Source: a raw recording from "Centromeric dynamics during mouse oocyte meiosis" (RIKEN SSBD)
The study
Confocal time-lapses of mouse oocytes in meiosis, on SUMO, the PIAS ligases, Sgo2 and PP2A at centromeres, and on centromeric cohesion.

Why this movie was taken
It is one recording of a set in which oocytes express mEGFP fused to PIAS1, PIAS2, PIAS3 or PIAS4, apparently so that the location of each ligase can be compared. Left panel: fluorescence, a maximum projection of 17 planes 1.5 µm apart, so depth is lost and overlap of colours may be only apparent. Green is mEGFP-PIAS1; magenta is not named for this set and is probably H2B-mCherry (chromosomes). Right panel: transmitted light, middle plane only. 0.166 µm per pixel, each panel about 43 µm wide; 220 frames about 3.03 min apart, 0 to 663.3 min. No treatment is recorded, nor is the stage at the first frame. Images are smoothed, gamma 0.8, with one fixed contrast per channel, so a weak channel can show mostly background; bleaching is uncorrected. Jumps of the whole field are probably microscope re-centring. One frame is missing and black.

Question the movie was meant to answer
Where is mEGFP-PIAS1 relative to the magenta signal, and does its distribution or intensity change over the recording?

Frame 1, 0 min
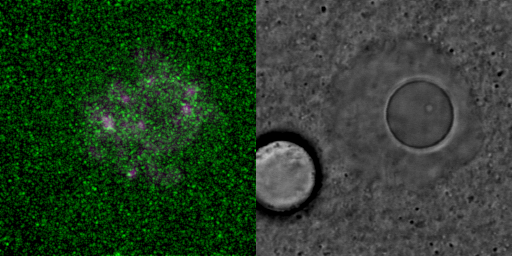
This is a fully grown mouse oocyte, still arrested in prophase I. Its large nucleus, the germinal vesicle, is intact: a smooth area about 25 µm across that excludes the granules of the cytoplasm and holds one round nucleolus of about 11 µm. The refractile sphere in the cytoplasm beside it is probably an oil droplet left by microinjection, the usual way to deliver mRNA for the fusion proteins.

In such oocytes, high cAMP keeps CDK1 inactive. Once CDK1 activates, the nuclear envelope breaks down, bivalents condense and a spindle assembles; separase later cleaves arm cohesin, while Sgo2-PP2A protects cohesin at centromeres. PIAS1 is a SUMO E3 ligase, generally nuclear in other cells. The recording asks whether it binds chromatin or centromeres, and whether it leaves when the nucleus opens.

The chromatin, probably marked by H2B-mCherry, is uncondensed, spread through the nucleus as faint patches with a few brighter clumps, some near the nucleolar edge. No separate bivalents are visible. mEGFP-PIAS1 is dim but already nuclear: its signal over the nucleus is about 1.7 times that over the surrounding cytoplasm, and it is somewhat brighter again over the chromatin clumps. Its expression is therefore low, and overlap in this projection cannot establish binding.

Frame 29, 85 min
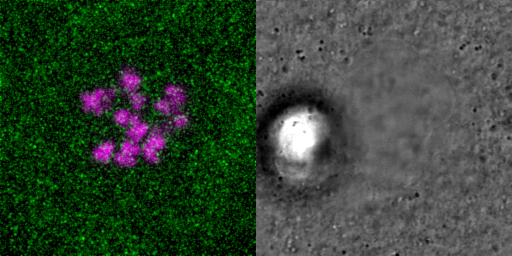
The oocyte has resumed meiosis: its nucleus has opened and its chromatin has condensed, probably because CDK1 became active. mEGFP-PIAS1 times the opening. Its nuclear excess stays near 1.7-fold until about 27–30 min, falls from 33 min and is gone by 39–42 min. The nucleolus shrinks but is still present at 39 min and is a faint smudge at 42 min; the nuclear area, still free of granules, then loses its sharp border. The nuclear envelope therefore probably became leaky at about 33–39 min, shortly before the nucleus visibly dissolved.

The chromatin first becomes thick strands, partly ringing the former nucleolus, then about a dozen compact clumps within roughly 18 µm. Mice have 20 bivalents, so some clumps must overlap or hold several. The brighter signal fits condensation, perhaps with more H2B-mCherry being made. No spindle is labelled.

While the nucleus was closed, mEGFP-PIAS1 was brightest at a few bright chromatin clumps, about 1.4 times the nuclear average. These foci fade together with the diffuse nuclear signal, probably by dilution into the much larger cytoplasm, though degradation is possible. The chromosomes brighten afterwards without regaining fusion signal, so the foci were not spill-over from the chromatin marker. No enrichment on the chromosomes stands above noise now.

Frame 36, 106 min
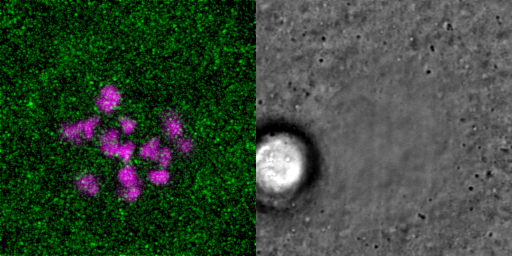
The bivalents are moving apart within the region left by the nucleus. The chromosome group widens gradually from about 19 to 22 µm between 85 and 106 min, with no sudden step. Gaps open between neighbours, though several clumps still touch or overlap, so 20 bivalents cannot be counted. The whole group also drifts, but drift alone would not widen it.

In other mouse oocytes, microtubules growing around the chromosomes after nuclear envelope breakdown separate the bivalents and push them outward before they align. The spread here, probably 65–75 min after breakdown, fits early prometaphase, but no microtubules are labelled. No metaphase plate has formed. A few outlying clumps have dimmed, possibly as they near the limits of the imaged depth.

The chromosomes still lie in granule-poor cytoplasm, and the faint arcs bordering it at 85–91 min, perhaps envelope or ER remnants, are no longer distinct.

mEGFP-PIAS1 remains at the level of even speckle, with no spots that persist on chromosomes; weak centromeric binding could still go undetected.

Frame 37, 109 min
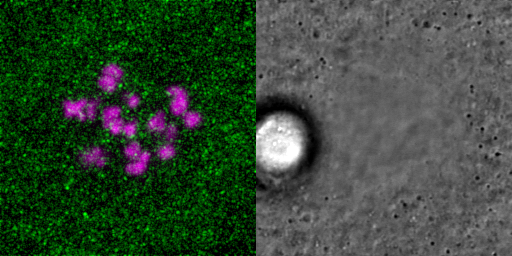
The bivalents have hardly moved relative to one another in these 3 minutes. The chromosome group and the oil droplet shifted together by about 4 µm, so this was a field jump, probably re-centring, rather than transport of chromosomes through the oocyte. The group is still about 23 µm wide and no plate has formed, so the oocyte remains in early prometaphase, with its bivalents spread through the granule-poor region.

The outlying clumps that had dimmed by 106 min are bright again, while a clump on the opposite side and one inside the group have faded. Different cytoplasmic granules are also in focus, so the imaged depth probably shifted too. This supports the earlier explanation that the dimming came from depth rather than loss of histone or decondensation, and suggests that the bivalents occupy much of the roughly 24 µm stack.

mEGFP-PIAS1 remains diffuse speckle. A fleck beside one clump resembles specks elsewhere and is not evidence of centromeric binding.

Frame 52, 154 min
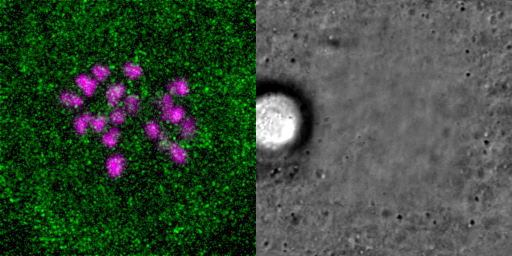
The oocyte is in prometaphase I, and its bivalents are rearranging within the chromosome group rather than spreading further. The group stays about 23 µm wide, but touching clumps resolve gradually until about 18 can be counted, close to the 20 bivalents of a mouse oocyte. From about 124 min a cleft opens through the group, leaving about 11 clumps on one side and 7 on the other.

This is probably not anaphase: the cleft opens slowly and unevenly, without two compact sets moving apart, and anaphase I usually comes many hours after envelope breakdown. In other mouse oocytes, bivalents move to the outside of the forming spindle and make a belt before aligning. The cleft could be a growing spindle seen from one side, but no microtubules are labelled and the projection hides depth.

mEGFP-PIAS1 speckle may be slightly stronger and less even across the cytoplasm, perhaps from continued synthesis. Specks over a few bivalents do not persist, so no chromosomal enrichment is established.

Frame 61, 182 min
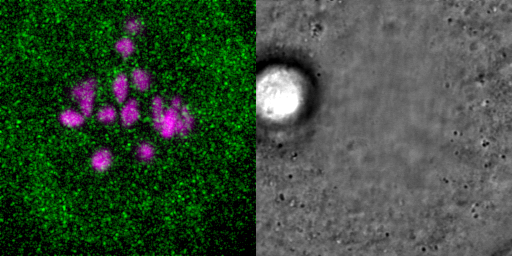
The bivalents are still being moved individually in prometaphase I. Most of the smaller subgroup gathers into one compact cluster: an outlying bivalent joins it by travelling about 4 µm between 164 and 170 min, and the rest close in by 182 min. Two clumps instead move outward at one end, so the group lengthens from about 19 to 25 µm, mostly after 173 min, while its width stays near 23 µm. The droplet shows that part of the late displacement is a whole-field shift, but this cannot stretch the group.

Microtubule forces on a reshaping spindle probably drive this, although rotation of the group could also bring clumps into overlap. Only about a dozen bodies now resolve, and no plate has formed. The two subgroups have not separated further, which strengthens the case against anaphase.

mEGFP-PIAS1 still shows no stable chromosomal enrichment. Its speckle looks slightly weaker around the bivalents than in outer cytoplasm, possibly through partial exclusion, though autofluorescence could give the same pattern.

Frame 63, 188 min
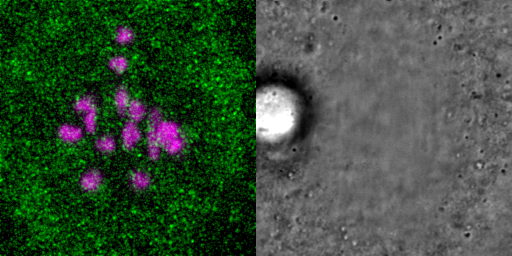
The bivalents keep moving individually in prometaphase I. Most of the large displacement is a whole-field shift, since the droplet moves with them by about 3 µm, but some bivalents move independently. One beside the cleft travels steadily about 3 µm relative to its closest neighbour over 6 minutes, ending nearer the compact cluster. The two outlying bivalents at the opposite end of the group also move outward slightly, so the group lengthens by about 2 µm while its width stays near 22 µm.

Microtubule forces, unlabelled here, probably drive these separate movements. The cluster looks tighter and brighter, through closer packing or overlap in the projection. The cleft has narrowed rather than widened, again arguing against anaphase, and no plate has formed.

mEGFP-PIAS1 shows no lasting spots on chromosomes. Its weaker zone around them persists and roughly matches the granule-poor cytoplasm, so it could reflect partial exclusion of the fusion or simply fewer autofluorescent organelles there.

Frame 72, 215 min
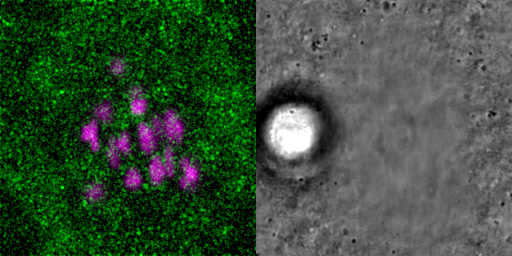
The bivalents are now being drawn back toward one another from the ends of the group, which fits early congression in prometaphase I, about 3 hours after envelope breakdown. One of the two outliers leaves its outer neighbour by 200 min and moves inward. The outermost follows between 200 and 206 min, while a clump at the opposite end also moves in or leaves the imaged depth. The group lengthens briefly to about 27 µm between its outermost clumps, then shortens to about 21 µm, mostly in those 6 minutes.

Meanwhile the compact cluster loosens into separate bodies from 194 min, so it was bivalents packed or overlapping, not fused, and the cleft fills in, again arguing against anaphase. Many bivalents now look elongated and roughly parallel to the group's long axis, probably because microtubules pull on both homologues, though biorientation cannot be shown without labelled kinetochores. No plate has formed.

mEGFP-PIAS1 is unchanged: flecks beside chromosomes do not persist, and the weaker zone around them remains.

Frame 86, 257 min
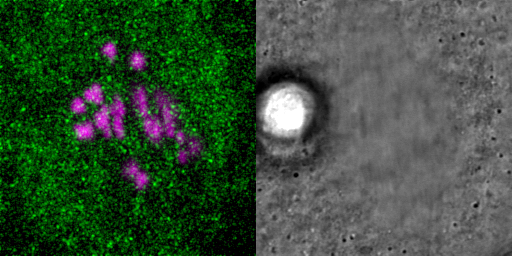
Most bivalents are drawing into a broad band, so congression is advancing but incomplete. The main body shortens along the group's long axis from about 19 to 10 µm, while its width reaches about 22 µm. Many bivalents lie roughly parallel, with their long axes across the band, as expected if unlabelled spindle microtubules pull their homologues toward opposite poles.

Alignment is not one-way. An outlier moves back from 230 min and appears to rejoin one end of the band by 251 min. Nearby, an elongated clump, probably two bivalents, resolves into two bodies that remain outside. On the opposite side another clump moves gradually outward by about 4 µm after 230 min and resolves into a pair. Unstable or incorrect microtubule attachments could cause such excursions. These stragglers mark late prometaphase rather than a finished metaphase plate, and their small numbers argue against anaphase.

mEGFP-PIAS1 specks over some bivalents around 230–242 min do not persist, so chromosomal or centromeric enrichment remains undetected.

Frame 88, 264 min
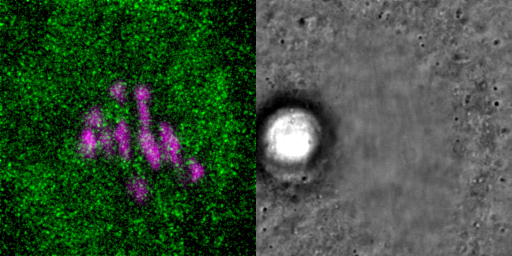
Congression is advancing: the stragglers on both sides are being drawn into the band of bivalents, bringing the oocyte closer to a metaphase I plate about 3.8 hours after probable envelope breakdown. Relative to the droplet, which shows a whole-field shift of nearly 5 µm, the two outliers move inward by about 1–3 µm. The one nearer the band now lies end to end with an elongated bivalent. The opposite pair moves in by about 2 µm, and the group shortens from about 23 to 17 µm.

Motion toward the middle from both sides fits kinetochore-microtubule pulling or chromokinesin-driven pushing on arms, neither labelled here. Some shortening could come from tilting, since bivalents at one end of the band and the opposite pair dim while the other end brightens, suggesting a depth change. The stragglers have not fully aligned.

mEGFP-PIAS1 is unchanged; specks over a few bivalents match the surrounding speckle and do not establish binding.

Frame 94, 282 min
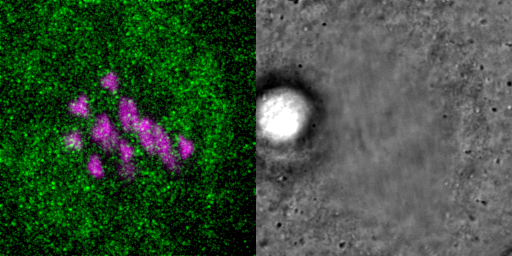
Congression in prometaphase I continues unevenly: bivalents are still changing position, and some move away from the middle while others join it. The elongated straggler at one end of the band travels inward, gaining about 5 µm on the neighbouring outlier, mostly between 267 and 279 min. It joins an oblique row of elongated bivalents about 12 µm long. The outlier itself remains outside.

On one flank, a clump resolves into two bodies from 273 min. One moves toward the opposite end of the group, leaving them nearly 6 µm apart by 282 min. These are more likely two overlapping bivalents than separating homologues, because no coordinated separation occurs elsewhere. Changing, incompletely stable kinetochore-microtubule attachments could explain such exchanges, though spindle rotation may contribute.

The group stays about 22 µm wide and its parallel arrangement has loosened, so a finished plate was less close than the 264 min note suggested.

mEGFP-PIAS1 remains diffuse and weaker around the chromosomes; specks over bivalents are no brighter than those in the cytoplasm.

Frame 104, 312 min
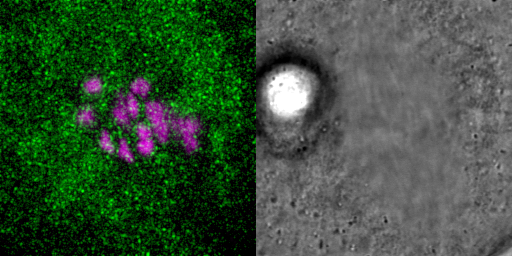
Congression is advancing again: bivalents at both ends of the group are drawn inward about 4.6 hours after probable envelope breakdown. The long-standing outlier stays outside until 297 min, then moves in by about 4 µm relative to the droplet by 306 min and comes to lie against the central bivalents. At the opposite end, a bivalent first separates outward from its neighbours by about 3 µm, then returns by about 2 µm after 306 min. The distance between these two thus grows from about 14 to 18 µm, then falls to about 11 µm.

Such reversals and quick inward moves fit kinetochores changing attachment until stable biorientation, though neither attachments nor tilting of the group can be seen. Several elongated bivalents again lie roughly parallel, so the arrangement loosened by 282 min is partly restored. Two bivalents on one flank move in only about 1 µm, and the group stays about 21 µm wide, so no compact plate has formed.

mEGFP-PIAS1 remains diffuse cytoplasmic speckle, with no lasting spots on bivalents as they align.

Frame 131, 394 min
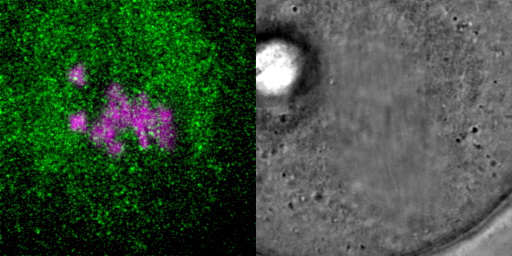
Congression in metaphase I preparation is nearly complete for most bivalents, but two remain outside, about 6 hours after probable envelope breakdown. At one end of the group, a thin row about 10 µm long at 351 min resolves by 366 min into two bodies, which rejoin the main body by 382 min. They were probably two bivalents lying end to end. By 394 min a flanking bivalent has joined too, leaving a broad mass about 14 by 12 µm in which individuals can no longer be counted.

The two stragglers stay about 3 µm apart from 327 to 366 min, then part to about 8 µm. Separate kinetochore attachments could explain this. The checkpoint may be holding anaphase back, but in other mouse oocytes it responds only weakly to a few misaligned bivalents [PMC3898714], so two stragglers need not be what delays it. No coordinated separation shows anaphase here.

The group also shifts gradually by about 4 µm relative to the droplet, toward the visible cortex. Early spindle migration is possible, but the droplet may have moved or the oocyte turned.

mEGFP-PIAS1 remains diffuse; specks over the packed bivalents resemble cytoplasmic speckle. The weaker zone seen earlier around the chromosomes has filled in, while cytoplasm on their cortical side has become dimmer.

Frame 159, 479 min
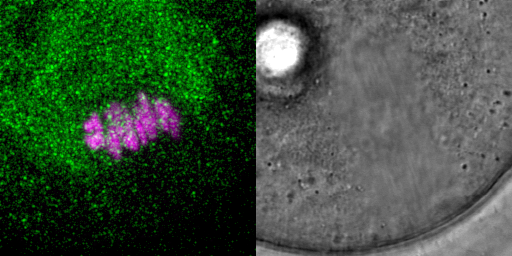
The oocyte has reached, or very nearly reached, metaphase I about 7.4 hours after probable envelope breakdown: its bivalents now form one band about 17 by 8 µm, in place of the broader mass and two stragglers. The farther straggler moves in mainly between 409 and 421 min, closing its gap to the other from about 7 to 3.5 µm, and the pair becomes one end of the band. A bivalent protruding toward the cortex is drawn in last, by 479 min.

Many bivalents lie side by side across the band, as expected once opposing pulls balance. Faint striations cross the elongated granule-poor zone, roughly perpendicular to the band, and are probably spindle fibres; the zone reaches close to the cortex. No coordinated separation shows anaphase.

The band ends about 2 µm nearer the visible cortex, which permits slow spindle migration. The droplet itself shifts after 463 min, so it is a poor reference.

mEGFP-PIAS1 gains no lasting chromosomal spots. Its channel has instead become polarised: cytoplasm around the plate and on its inner side has brightened, while the cortical side is several times dimmer, with the border along the plate. The fusion may be unevenly retained, but mitochondria gather around the meiosis I spindle in other mouse oocytes [PMC6959240], so autofluorescent organelles could give this pattern, as could uneven imaging depth.

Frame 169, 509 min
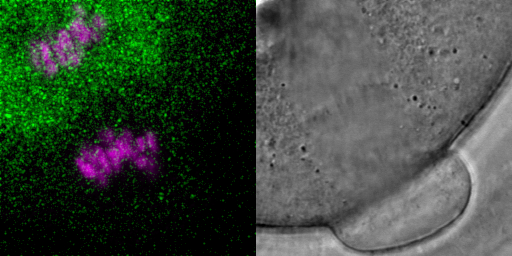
The oocyte has entered anaphase I, about 7.8 hours after probable envelope breakdown: its homologous chromosomes separate and a first polar body begins to form. The bivalents hold their band until 500 min. By 503 min the group stretches along the spindle axis, from about 12 to 15 µm, and by 509 min it has split into two similar sets about 20 µm apart. This confirms the metaphase reading at 479 min.

Such abrupt, coordinated parting fits APC/C releasing separase to cleave arm cohesin, with Sgo2-PP2A keeping sister centromeres joined; none of these is labelled. Faint parallel striations midway between the sets are probably the spindle midzone.

The cortex nearest the outer set bulges outward about 24 µm wide, though the chromosomes are not yet inside it and cytokinesis is unfinished.

mEGFP-PIAS1 specks overlie the inner set, within brighter cytoplasm, but scarcely the outer set. They therefore probably reflect surrounding cytoplasm and noise rather than chromosomal binding.

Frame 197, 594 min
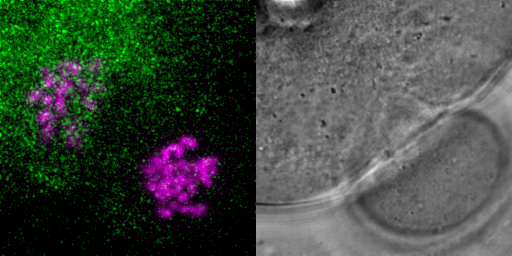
The oocyte has completed meiosis I and is moving into meiosis II. By 524 min the outer chromosome set lies inside a large polar body bounded by the cleavage membrane, and the sets are about 30 µm apart, against 20 µm at 509 min. Anaphase spindle elongation and cortical contraction probably drove this.

Both sets compact, most clearly by 536 min, then open from bars into arcs or rings by 578 min, and loosen into many separate bodies about 13–15 µm across by 594 min. They stay condensed and no nucleus re-forms, as expected if CDK1 activity rises again without an interphase. The oocyte's set is probably entering prometaphase II, with sister chromatids held by centromeric cohesin, though neither is labelled. Tilting from edge-on to face-on may contribute to the rings and to the shrinking projected gap, about 23 µm by 594 min.

mEGFP-PIAS1 remains mostly in oocyte cytoplasm, with little in the polar body. Pale specks over both sets could be noise or bleed-through, so binding remains unproven.

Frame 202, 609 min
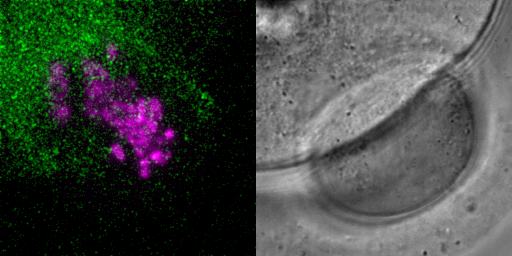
The two chromosome sets are probably being turned toward the optical axis as the oocyte and polar body rotate, rather than physically rejoining after meiosis I. The projected gap between them shrinks steadily from about 23 to 10 µm until they overlap. Meanwhile a clear lens about 28 µm long opens beside the cleavage membrane, as expected if this boundary is now seen obliquely, although a granule-poor cortical zone could add to it. This strengthens the tilting proposed at 594 min.

Both sets remain condensed. The oocyte's chromosomes also change from a rounded group into a separate row about 10 µm long beside a larger mass, while several polar body chromosomes stand apart. Prometaphase II spindle forces may be rearranging the oocyte's set, but a ring seen edge-on could look similar, and the unequal groups do not establish anaphase II.

mEGFP-PIAS1 remains mainly in oocyte cytoplasm and scarce in the polar body. Pale specks over both sets form no persistent centromeric pattern.

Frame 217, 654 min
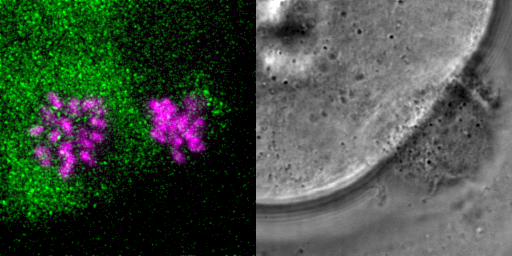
The oocyte's chromosomes are in meiosis II, still condensed and not forming a nucleus. The row that stood apart at 609 min rejoins its larger group by 624 min, so it was one side of a ring or an unaligned subgroup, not anaphase II. The group opens into a ring at 639 min. By 654 min it is a rosette of nearly 20 compact bodies across 13–14 µm, close to the 20 sister-chromatid pairs expected. Many now point outward from its middle, as in a chromosome ring or plate viewed along the spindle axis. Prometaphase II is likely, but a metaphase II plate seen face-on cannot be excluded in this projection.

The two sets part again to about 18 µm between centres. As they do so, the clear lens resolves by 648 min into the part of the polar body overlapping the oocyte, so it was not a cortical zone. This supports rotation.

Dark granules gather in the polar body at 648–651 min, when its outline is still smooth and round. By 654 min that outline has gone within one interval, leaving a smaller, ragged, granular remnant, so the polar body has probably collapsed, although a focus change may contribute. Its chromosomes stay compact.

mEGFP-PIAS1 remains in oocyte cytoplasm and is weaker over the chromosomes than around them; specks over them match its speckle.

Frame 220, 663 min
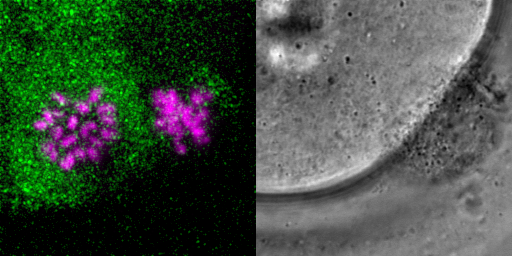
The oocyte's chromosomes stay condensed in meiosis II as the recording ends, about 2.6 hours after anaphase I began. About 20 compact bodies keep a rosette about 14 µm across, many still pointing outward. Neighbours change spacing, and two along one edge stand farther out by 663 min. This is either prometaphase II or a metaphase II plate seen face-on; the projection cannot separate them. Unlabelled microtubules probably move individual sister-chromatid pairs, though slow rotation could also alter the projected pattern. The polar body chromosomes stay condensed and more tightly packed, about 18 µm away, so the two sets neither approach nor part measurably.

The polar body remains granular and ragged, which makes degeneration more likely than a brief focus change, though its chromatin shows no clear fragmentation.

mEGFP-PIAS1 stays mainly in oocyte cytoplasm and is weaker over the oocyte's chromosomes than around them. A faint patch persists beside the polar body chromosomes, either retained fusion or autofluorescence. Overall, this movie shows a dim but clear nuclear excess before envelope breakdown, about 1.7-fold, then no detectable lasting chromosomal or centromeric enrichment; weak binding cannot be excluded.

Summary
This mouse oocyte resumed meiosis, divided its homologous chromosomes and entered meiosis II without re-forming a nucleus. It began in prophase I, with an intact germinal vesicle. The nuclear envelope probably became leaky at about 33–39 min, when mEGFP-PIAS1 left the nucleus, and the nucleolus was almost gone by 42 min, as chromatin condensed into bivalents. CDK1 activation normally drives these changes.

The bivalents spread to about 23 µm by 109 min, then moved individually through prometaphase I. Congression was uneven: outliers moved in, out and back until about 421–479 min, when one band formed. Spindle microtubules, unlabelled here, probably drove these movements.

Anaphase I began at 503 min. By 509 min two sets lay about 20 µm apart while the cortex bulged outward, and by 524 min the outer set was inside a large polar body. Elsewhere, separase cleaves arm cohesin at this step while Sgo2-PP2A protects centromeric cohesin. Consistent with meiosis II, the oocyte's set stayed condensed and resolved into a rosette of about 20 bodies by 654–663 min, either prometaphase II or a metaphase II plate seen face-on.

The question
The movie answers partly. At 0–30 min, mEGFP-PIAS1 is dim but clearly nuclear, about 1.7 times the cytoplasm, and brightest at a few chromatin clumps. This excess falls from 33 min and is gone by 39–42 min, which fits release into the cytoplasm at envelope breakdown, although degradation is possible. Afterwards no chromosomal or centromeric enrichment persists (182, 264, 479 and 663 min): specks over chromosomes match the surrounding speckle.

The later signal lies in oocyte cytoplasm. It is weaker around chromosomes at about 160–280 min, then brightens around the plate and on its inner side while dimming toward the cortex (394–500 min), and it stays mostly low in the polar body. Changing depth and autofluorescent organelles could contribute, so this is not firm evidence that the fusion itself redistributed.

The absence of spots should not be generalised. Two other oocytes of this study expressing the same fusion show clear spots on chromosomes late in their recordings, after about 535 min. This oocyte may simply express less, and weak or brief binding cannot be excluded.

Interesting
1. The cortex bulged about 24 µm wide at 509 min, before the outer chromosomes entered it, and the polar body became about 32 µm long. The granule-poor spindle zone already reached close to the cortex. In other mouse oocytes, movement of the spindle after anaphase onset makes the cortex protrude [PMC6168559], and slow-moving, long spindles leave large polar bodies [PMC7341875]. The order is clear; that cause is a guess here. Image actin and spindle poles in 3D through anaphase.

2. Individual bivalents left and rejoined the group for hours before anaphase. This could reflect attachment correction. Whether the last stragglers delayed anaphase is doubtful, because the checkpoint responds weakly to a few misaligned bivalents [PMC3898714]. I am fairly sure of the movements only. Track kinetochores and Mad2 in 3D, then inhibit Aurora kinases or the checkpoint.

3. The polar body turned granular at 648–651 min and lost its smooth outline by 654 min, while its chromosomes stayed compact. It is probably degenerating, perhaps through membrane damage or phototoxicity; I am moderately sure. Test with a membrane-permeability dye, a caspase reporter and unimaged controls.

